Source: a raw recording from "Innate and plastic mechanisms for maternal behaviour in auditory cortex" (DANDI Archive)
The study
Isolated mouse pups emit ultrasonic distress calls, and virgin females can learn to retrieve pups while co-housed with a mother and litter. The authors imaged excitatory or inhibitory neurons in the auditory cortex of female mice during tones, pup calls and altered calls, to ask how much of the sensitivity to calls is innate and how experience and oxytocin shape it.

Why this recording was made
It is one of many, collected to compare neural responses across sounds and animals with different pup experience. Here a pup-experienced (co-housed) virgin female, C57BL/6, hears pup calls morphed in tempo (changed interval between syllables). Two-photon imaging in vivo, right auditory cortex, excitatory neurons with a calcium indicator (not named); a cell brightens as calcium rises with firing. One grey panel, 0.256 s per frame, 58.6 s, an excerpt (raw frames 252-485 of 1220). Sound times are not stored and the scale is unknown. Each frame is a running mean of 5 (1.3 s), lightly smoothed, with fixed contrast, so fast events are blurred. Motion and bleaching are uncorrected; fine flickering grain is photon noise. The excerpt was not chosen for its content and may be uneventful.

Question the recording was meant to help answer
Do excitatory neurons change brightness while morphed calls are played, and if so which cells, when and for how long?

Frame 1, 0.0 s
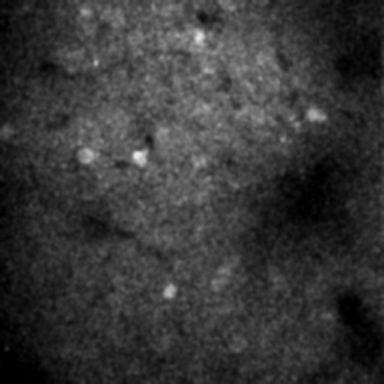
Excitatory neurons of the right auditory cortex sit here in a dense felt of their own dendrites and axons, the neuropil, which gives the diffuse grainy glow. Auditory input, arriving largely through the thalamus and local cortical connections, depolarises them. Spikes then open voltage-gated calcium channels, and the indicator reports the calcium until it is pumped out, typically over about a second. In auditory cortex generally, firing is sparse and local inhibition limits which cells answer a sound. This experiment asks whether changing the interval between pup-call syllables alters which cells respond in a female that has lived with pups, since tempo may help identify a call.

At this moment only a handful of cell bodies stand out: a round one and a brighter, angular one beside a small dark gap, with others scattered farther away. Most neurons barely rise above the neuropil, a few as faint discs or rings, consistent with indicator kept out of the nucleus. The dark gaps and broad shadows are probably blood vessels, which contain no indicator and block light from tissue beneath.

The bright cells could be firing, or simply have high resting calcium or more indicator. One averaged frame cannot separate these, so this serves as the baseline for each cell.

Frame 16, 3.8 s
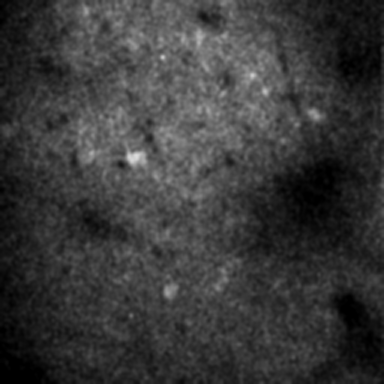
Several neurons are probably clearing calcium after firing that began before the excerpt opens. Over about 3 s the round cell fades almost into the neuropil, while the angular cell, the cell near the upper vessel gap, the one at the lower end of the thin vessel and the lower isolated cell all dim. The neuropil glow and the dark vessel profiles hold steady meanwhile, so the same slice of tissue stays in focus, and pumps removing calcium after shared activity explain the fading best. What drove that activity lies outside this record.

By 3.8 s the angular cell brightens again, mainly on its left side, where a thin process, possibly a dendrite, now shows. It has probably resumed firing, though an overlapping neighbour could contribute. Separately, one punctum at the upper left flares around 0.5–1.3 s and is gone by 2.6 s, perhaps a brief calcium rise in a bouton or dendrite. None of this can yet be tied to a call.

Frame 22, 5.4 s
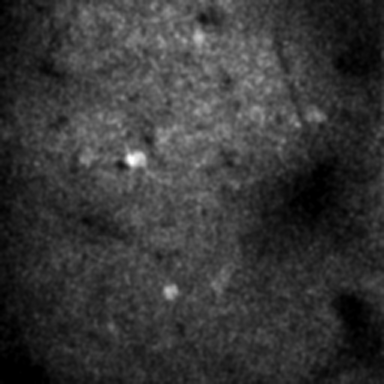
The angular neuron probably fires during this interval. It keeps its place and its thin process while it brightens, most clearly from 3.8 to 4.6 s, and stays bright to 5.4 s, as continued spiking or slow indicator decay would allow. The gain is greatest in the left lobe that carries the process, so this may be the cell's dendrite-bearing side or a neighbour pressed against it.

Activity also appears elsewhere while the vessel profiles hold steady. Three separate puncta in the upper neuropil are bright together from about 3.6 to 4.6 s and nearly gone by 5.1 s. Thin neurites probably filled briefly with calcium, and small processes can clear it quickly. As they fade, the lower isolated neuron and the cell beside the upper vessel gap rise modestly, the lower one peaking near 5.1 s. These loosely timed rises could reflect shared input or a change in brain state. With no sound times, no response can be assigned to a call.

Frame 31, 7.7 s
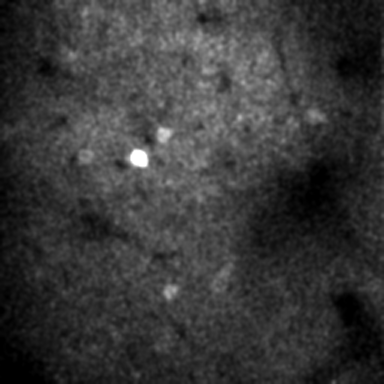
Two neurons flanking the dark gap probably fire strongly here, one after the other within about a second. The bright spot beside the gap has two lobes. At 5.4 s the left lobe, with its process, is the brighter; the right lobe then brightens, dominates by 6.7 s, and stands alone as a compact, saturated soma by 7.7 s, while the process is lost in its glare or dims. The lobes change in turn while the vessels and gaps beside them keep their form, so they are probably two neighbouring structures active in sequence, such as a dendrite or second cell and then this soma.

The soma just above emerges as a faint ring by 6.1 s and stays bright, as expected when calcium rises in cytoplasm around an indicator-poor nucleus. The cell beside the upper vessel gap peaks near 6.1 s and then dims, a separate calcium rise and clearance. Saturation hides the peak of the brightest soma.

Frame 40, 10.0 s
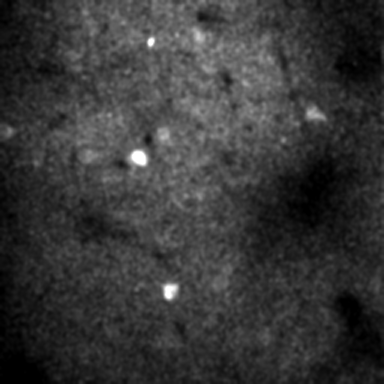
Several separated structures probably become active together here, led by the lower isolated neuron. That neuron stays dim until about 8.7 s, then brightens steadily to 10.0 s while keeping its place and outline, as expected if spikes bring in calcium faster than it is cleared. The cell beside the upper vessel gap rises to about 9.5 s, a soma at the far left appears, and the cell near the lower end of the thin vessel starts to brighten by 10.0 s, its pointed pyramidal shape showing as it does. The vessels and the neuropil pattern stay the same, so shared input or a brain-state change explains the grouping better than refocusing.

A punctum in the upper neuropil, absent at 8.2 s, saturates by 9.2–9.5 s. It looks too small for a whole soma and is probably a dendrite or other neurite filling with calcium. Meanwhile the soma above the saturated cell eases, probably clearing calcium, and the saturated soma's own activity remains unreadable.

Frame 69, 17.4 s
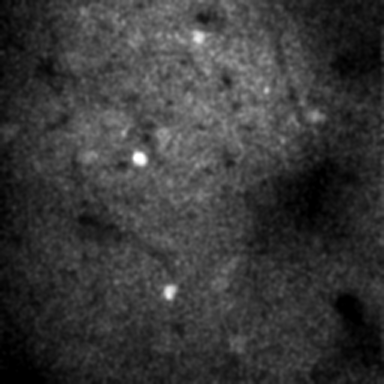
The soma above the saturated cell probably fires a burst near 12 s, the clearest single event so far. It is dim at 11.3 s, saturates by 12.5 s, falls sharply by 13.8 s and fades to a faint ring by 17.4 s. Its place is constant and the nearby gap keeps its form, so spike-driven calcium entry and slower clearance explain both limbs.

Other neurons fire at their own times. The cell at the lower end of the thin vessel brightens near 11 s and again, more strongly, near 14.6 s. The saturated cell eases near 12 s and regains strength over the next 2 s, so it probably fires again before shrinking by 17.4 s. The lower neuron declines from its peak near 10.2 s, then rises a second time with the cell beside the upper vessel gap, both peaking near 16.4 s; these two may share input. The upper punctum has almost vanished by 11.3 s, so it was short-lived.

Most peaks fall at different times, as sparse activity predicts, and none can be linked to a call.

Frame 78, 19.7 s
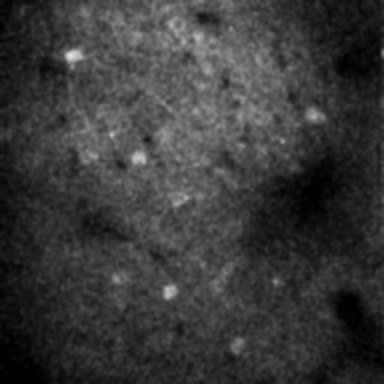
The long-saturated neuron beside the dark gap is probably clearing calcium, because it dims steadily from 17.4 to 19.7 s while the thin vessel and the neighbouring gap keep their form. After some ten seconds of very high signal, its firing has evidently slowed or stopped. The lower isolated neuron and the cell beside the upper vessel gap decline more mildly over the same period, after their joint rise near 16.4 s.

Other neurons become active as these fade. A round soma low in the field brightens from about 17.4 s. An angular mid-field neuron joins it, mainly from 18.9 s, and a straight thin process, probably a dendrite or axon, becomes visible. At the upper left, a neuron barely visible at 18.9 s brightens strongly by 19.7 s, with a faint process below it that may be its dendrite. Each rises in place, and the surrounding tissue pattern does not change, so calcium entry is the likely cause. Such gathering activity could come from a sound or from a change in brain state.

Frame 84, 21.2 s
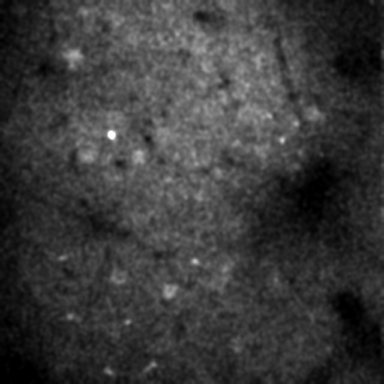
Neurons and neurites across the whole field are probably activated together, the broadest event so far. By 20.7 s about a dozen separate structures are bright at once, compared with seven or fewer earlier. The upper-left neuron peaks near 20.5 s, the punctum left of the dark gap saturates by about 20.5 s, and small puncta and short segments light up around and below the lower neuron and near the thin vessel. The larger vessels and neuropil pattern remain in register, so a shared drive, such as a sound or a change in brain state, explains this better than a new slice.

Many puncta are too small for somata and are probably dendrites or axons cut across. Several in the lower field rise together, so some could be branches of one or a few neurons rather than many independent ones.

Other cells do not join in. The lower isolated neuron and the formerly saturated soma keep dimming, and the angular mid-field cell is already declining by 21.2 s. The upper-left neuron also dims by then, as its calcium clears.

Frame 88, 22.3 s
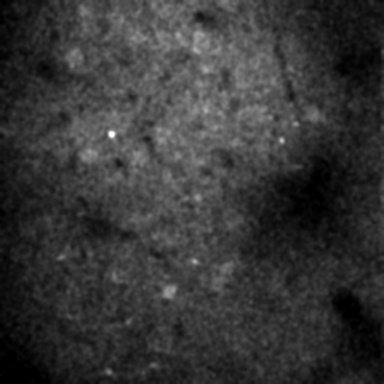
The field-wide activation reaches its end and the neurites clear their calcium. Bright structures are most numerous near 21.5 s and far fewer by 22.3 s, as the lower puncta and the oblique segments fade almost in step. One punctum just above the lower neuron peaks slightly later, near 21.8 s. Falling within about a second of one another fits fine processes emptying after a common burst of input.

The upper-left neuron continues to dim from its peak and leaves a faint rounded profile. Its small changes of outline are no larger than photon noise would produce. The formerly saturated soma nearly merges with the neuropil by 22.3 s, so its calcium has returned close to rest about 5 s after it left saturation.

The bright punctum by the dark gap shrinks slightly but stays intense, outlasting its neighbours. Repeated spikes or local dendritic calcium entry could sustain it for about 2 s. The lower isolated neuron keeps its dim, steady level and takes no part.

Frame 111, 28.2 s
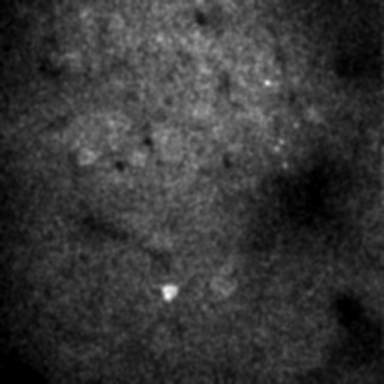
Several separated neurons probably fire together near 23.3 s, then clear calcium over the next 2 s. The soma below the upper vessel gap, the cell at the lower end of the thin vessel and, more weakly, the upper-left neuron and a soma low in the field all brighten within about a second. They then fade while the thin vessel keeps its line. The upper-left neuron and the low soma had also joined the broader event 3 s earlier, so this is probably a second, smaller volley of shared input, perhaps from a sound or a change in brain state. The bright punctum by the dark gap finally clears as it occurs.

Activity is then low until about 27 s. The lower isolated neuron, which did not join the volley, brightens sharply between 27.1 and 28.2 s, in place, and so probably fires. A punctum near the thin vessel lights up over the same second, and the lower neuron's oblique neighbour may brighten slightly, so this too could involve some shared drive. No call can be assigned.

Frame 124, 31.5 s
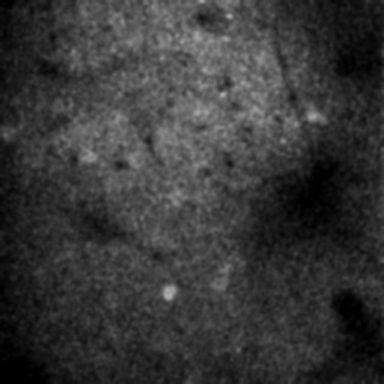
A mid-field neuron and a soma low in the field probably fire together, while the lower isolated neuron clears its calcium. The mid-field neuron emerges as a ring by 29.2 s, peaks near 30.0 s and weakens by 31.5 s. The ring shape fits raised calcium in cytoplasm around an indicator-poor nucleus. The low soma rises and falls with it, also peaking near 30 s. This is the same pair that brightened together near 19.7 s, so they probably share input although they lie well apart.

The lower isolated neuron dims from about 28.4 s, most quickly over the first second or so, as expected after a short burst. The upper-right puncta, probably neurites, fade mostly between 28.7 and 29.7 s.

The cell at the lower end of the thin vessel brightens from about 30.5 s, a modest calcium rise. The vessels and gaps keep their form throughout. Without sound times, none of these rises can be called a response.

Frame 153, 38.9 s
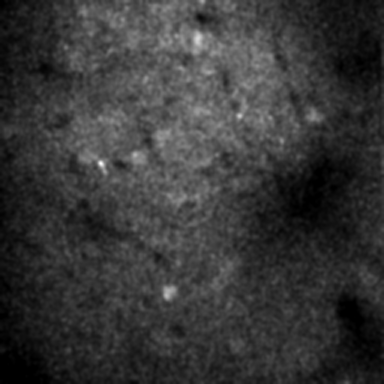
The neuron beside the dark gap, the one that saturated earlier, probably fires a second strong burst. It is barely above the neuropil at 32.8 s, bright by 34.0 s and peaks near 34.6 s. It falls by about 36 s, rises slightly again near 37.4 s and is a dim disc by 38.9 s. The neighbouring gaps stay in place, so spikes and clearance explain the course. The late shoulder suggests that further spikes, rather than slow decay alone, prolonged the signal to about 5 s. Whether a call drove them is unknown.

Other structures are active at their own times. The cell below the upper vessel gap peaks near 33.3 s, and a soma at the far left near 34.6 s. A punctum at the upper left lights up from about 36.1 to 38.1 s, and the lower neuron rises modestly near 37.9 s. The new punctum with a short tail left of the gap, absent at 37.6 s and bright by 38.9 s, is probably a neurite filling with calcium. This staggered pattern fits sparse firing.

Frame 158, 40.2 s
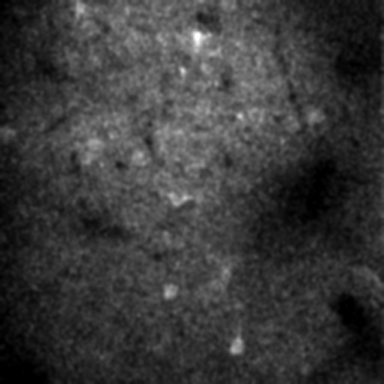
Neurons and neurites across the field probably become active together again, a smaller version of the event near 21 s. About nine structures are bright by 39.9 s, against two or three shortly before. The low soma rises from a faint disc to a bright teardrop, and its thin upward process, probably an apical dendrite, appears by 40.2 s as calcium enters it too. The mid-field neuron peaks near 39.7 s as a curved, angular profile. These two also rose together near 19.7 and 30.0 s, so they probably share an input that returns about every 10 s here. Regular sounds could do this, but so could an internal rhythm.

The cell below the upper vessel gap brightens further, and puncta light up in the upper neuropil. The vessels and large shadows stay in register, though a slight movement of the tissue could add to some gains.

The tailed punctum fades to almost nothing as its calcium clears, and the lower isolated neuron dims slightly and does not join in.

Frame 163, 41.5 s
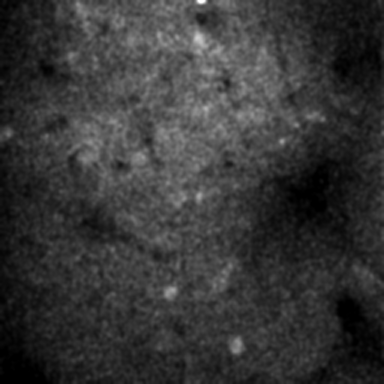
The neurons that fired together near 40 s are probably clearing their calcium. The mid-field neuron falls steadily, its curved profile breaking into two fainter spots by 41.0–41.2 s as it nears the noise. The cell below the upper vessel gap dims in place. The low teardrop soma reaches its peak slightly later, near 40.7 s, then dims and loses its apical process; a thin dendrite falls below visibility sooner than a soma because it contains less indicator. The small upper punctum is almost gone by 40.7 s. The vessels and gaps keep their form, so clearance rather than reslicing explains this shared decline.

Beyond the upper gap, a profile at the edge of the imaged area does the opposite. It brightens by 41.0 s and saturates by 41.5 s. The gap beside it does not move, so sideways drift is unlikely, and it is probably a cell firing just out of view. The lower isolated neuron changes little, as does the dim cell at the lower end of the thin vessel.

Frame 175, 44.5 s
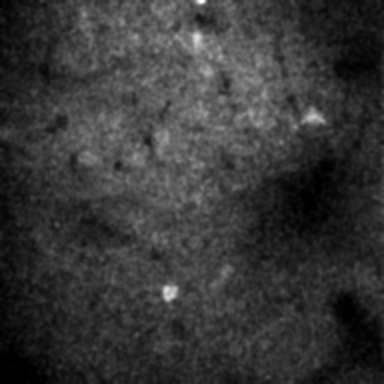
The lower isolated neuron and the cell at the lower end of the thin vessel probably begin to fire together late in this interval. Both are dim at 43.0–43.5 s, then brighten together to 44.5 s, the second regaining its triangular shape as it fills with calcium. The two also brightened within a second of each other near 10–11 s, so they may share some input, although each has fired alone at other times.

The tissue is briefly nudged at about 43.5–44.0 s. The thin vessel weakens and the whole field slips slightly, as a small movement of the mouse would produce. This may explain why the vessel-side cell looks flattened just then, and it makes the first part of the rise less certain. By 44.5 s the oblique neighbour has not brightened with the lower neuron, which favours calcium entry.

Earlier, the teardrop soma fades as its calcium clears. The cell below the upper vessel gap rises in place to about 43.0 s and then eases, a separate short event that precedes the movement. No call can be assigned to any of this.

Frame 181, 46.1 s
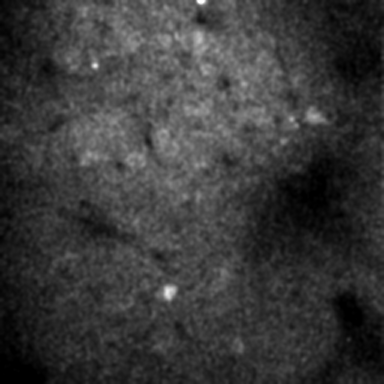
The lower isolated neuron and the cell at the lower end of the thin vessel peak together near 45.1 s and then clear calcium in parallel. The thin vessel has regained its line by then, so the brief movement before the rise does not account for the peak. The vessel-side cell falls faster, keeping its triangular outline as it dims towards 46.1 s, while the lower neuron stays brighter. A shared drive to both is therefore plausible, with the lower neuron perhaps firing more spikes.

A small soma beneath the cell below the upper vessel gap brightens slightly near 45 s, then fades, so it may have taken a weak part in the same event. The profile at the imaging edge remains bright.

The upper-left punctum, barely visible at 45.6 s and bright by 46.1 s, is probably a neurite filling with calcium. It appears where a punctum flared near 0.8 s, so the same neurite may have become active again.

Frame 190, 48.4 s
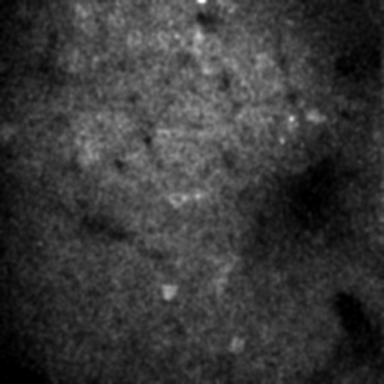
A neurite beside the cell at the lower end of the thin vessel fills with calcium, probably on its own. One punctum in the row there saturates by 46.6 s, peaks near 47.1 s and fades through 48.4 s, while its neighbours and the vessel line change little. The upper-left punctum peaks near 46.6 s and is fading by 47.1 s. That lifetime is close to the averaging window, so it was probably a very brief calcium event.

The mid-field neuron and the low soma then begin to rise together again from about 47.6–48.1 s. The mid-field neuron appears with a dark centre, probably its indicator-poor nucleus, and a beaded spot to one side that may be a process. This joint rise follows those near 19.7, 30 and 40 s, again after roughly 10 s, which strengthens the case that the two share an input.

The lower isolated neuron returns to its moderate resting level by about 48 s, completing its clearance. The vessels and gaps keep their form, so these changes are better read as activity than as a new slice.

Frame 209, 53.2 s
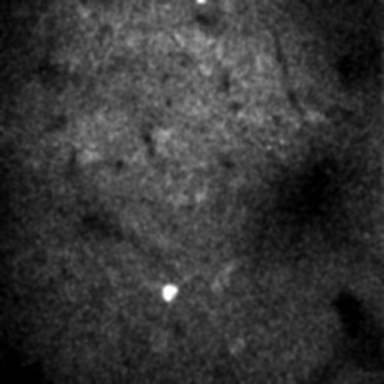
The lower isolated neuron probably fires a strong burst at the end of this interval, one of the clearest events so far. It stays moderately bright to 52.5 s, then saturates by 53.2 s. Thin processes now radiate from it, probably its dendrites, faintly visible because their calcium has risen too; in other cortical neurons, spikes travel back into dendrites and open calcium channels there. The oblique neighbour keeps its place without brightening, and the thin vessel keeps its line, so better focus is a poor explanation. Saturation hides the peak, and no call can be assigned.

Earlier, the mid-field neuron and the low soma complete their joint event. Both peak between about 49.9 and 50.9 s, the mid-field cell more strongly than before, and both are fading by 53.2 s. Their shared time course, again about 10 s after the last one, fits common input better than slow drift of the tissue. The input could be a regularly repeated sound, but the sound times needed to test that are missing.

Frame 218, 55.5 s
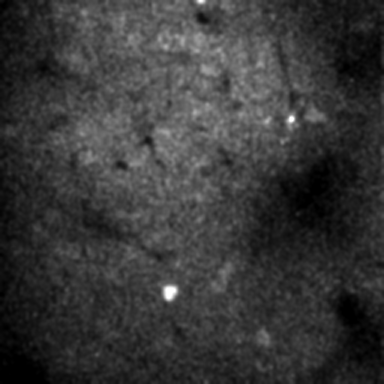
The lower isolated neuron probably still holds raised calcium from its burst, because its soma remains saturated throughout the interval, over 2 s after it first did so. Continued spiking or slow clearance would both keep it there, and saturation hides any decline. Its dendrites fade between about 54.0 and 54.8 s. The vessels and gaps keep their form meanwhile, so loss of focus is an unlikely cause. In layer 5 cells of visual cortex, dendritic calcium signals rise and decay faster than somatic ones (PMC6974354), and the same difference probably shows here, although a faint signal also sinks into the noise sooner.

Two other structures become active. At the thin vessel's lower end, one punctum rises from 54.8 s and saturates by 55.3 s, probably the neurite that flared near 47 s. A second soma, beside the now quiet low soma, brightens from about 55 s. The soma beside the mid-field gap stays at its dim level. The staggered timing again fits sparse firing.

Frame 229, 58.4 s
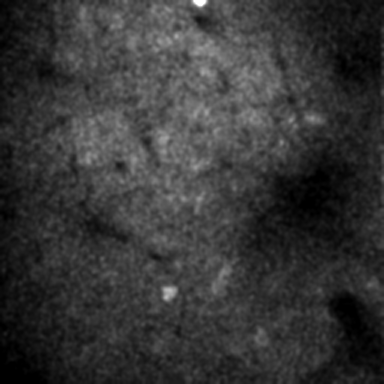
The lower isolated neuron is probably clearing the calcium from its burst. Its soma drops out of saturation from about 56.6 s and dims steadily to 58.4 s, keeping its place as its outline returns. Its oblique neighbour does not fade over the same time, so general defocus is a poor explanation. Elevation for about 5 s suggests that spiking continued after the burst began, or that the indicator is slow.

The punctum at the thin vessel's lower end stays saturated to about 56.6 s, then fades almost completely by 58.4 s, as a neurite clearing calcium would. The second low soma stays moderately raised, while the soma beside the mid-field gap is essentially unchanged.

The tissue shifts slightly again from about 57.4 s: the thin vessel weakens and the whole field slips a little. Beyond the upper vessel gap, the profile at the imaging edge grows brighter at the same moment. It may be firing, but the slip also brings more of it into view. No call can be assigned to these changes.

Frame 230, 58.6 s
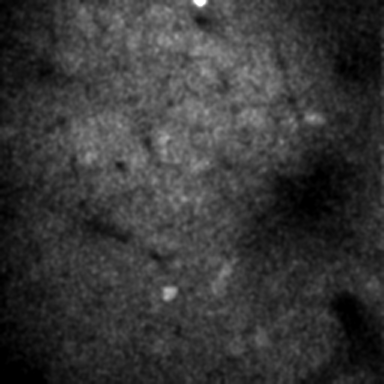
No neuron shows a clear burst in this last quarter second, which is too short for much calcium to enter or clear, and successive averaged frames share most of their data. The lower isolated neuron continues its slow decline in the same place, so its burst has not visibly restarted. The first low soma and the cell at the thin vessel's lower end look slightly brighter, and the mid-field neuron has become faintly visible over the last second. These could be the start of new calcium rises, but the small slip of the tissue makes them uncertain. The profile at the imaging edge still saturates, so its calcium cannot be judged.

Across the excerpt, single neurons fire at scattered times, most strongly the cell beside the dark gap and the lower isolated neuron, and a pair in the mid and low field rises together about every 10 s. Two wider events, near 21 and 40 s, involve many structures at once. Without sound times none can be called a response to morphed calls.

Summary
Auditory cortical excitatory neurons integrate thalamic and local input. When they spike, calcium enters and the indicator brightens, then dims as pumps clear it. Here most neurons stay close to the neuropil glow, and a few somata rise at different times, which fits sparse activity. The cell beside the dark gap is the strongest: raised from about 4 to 19 s, mostly saturated, then active again at 34–38 s. The lower isolated neuron fires near 10, 16, 28, 45 and 53 s, the last time with visible dendrites, and the soma above the gap fires near 12.8 s. Some activity is shared. Many neurites and several somata light up together at 20–22 s, fewer near 23.3 s and again near 40 s. The focal plane is essentially steady, because vessels and resting neuropil keep the same pattern throughout, apart from small movements near 43.5–44 s and after 57.4 s. Most brightness changes can therefore be read as calcium.

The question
The movie answers this partly. Excitatory neurons clearly change brightness: about a dozen somata and a larger number of small neurites do so within a minute. Most single events last roughly 1.5–4 s at half height, blurred by 1.3 s averaging; the lower neuron's last event lasts about 4–5 s, and the cell beside the dark gap stays raised for about 15 s. Whether morphed calls drove any of them is not answered, because sound times are missing. Field-wide events could be responses to sound, changes in brain state or effects of movement. Nor can effects of tempo or pup experience be judged from one animal's unaligned excerpt.

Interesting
1. A mid-field neuron and a soma low in the field, well separated, rise together near 19.7, 30, 40 and 50 s (correlation of their signals 0.84). In another recording of the same cells in this mouse they again rise together (0.61), but not at steady 10 s steps. They probably share an input; a repeated sound or an internal rhythm could set the spacing. Confidence in shared activity is moderate; in the rhythm, low. Aligning the full recording to sound times would test it.

2. At 20–22 s, up to about 14 separate structures are bright at once, against seven or fewer before and usually two to five. Many are puncta, so this could be branches of a few neurons or a true population volley. Confidence that it is activity, not focus, is fairly high; the cause is unknown. A structural label with tracing, plus sound and movement records, would separate these.

3. The lower neuron's processes appear with its burst at 53.2 s but fade by 54.8 s while its soma stays saturated and the focal plane is steady. Faster dendritic than somatic decay, known in layer 5 cells of visual cortex (PMC6974354), could explain this. Confidence is moderate to low, because the processes are faint and the soma is saturated. Faster imaging without saturation would test it.

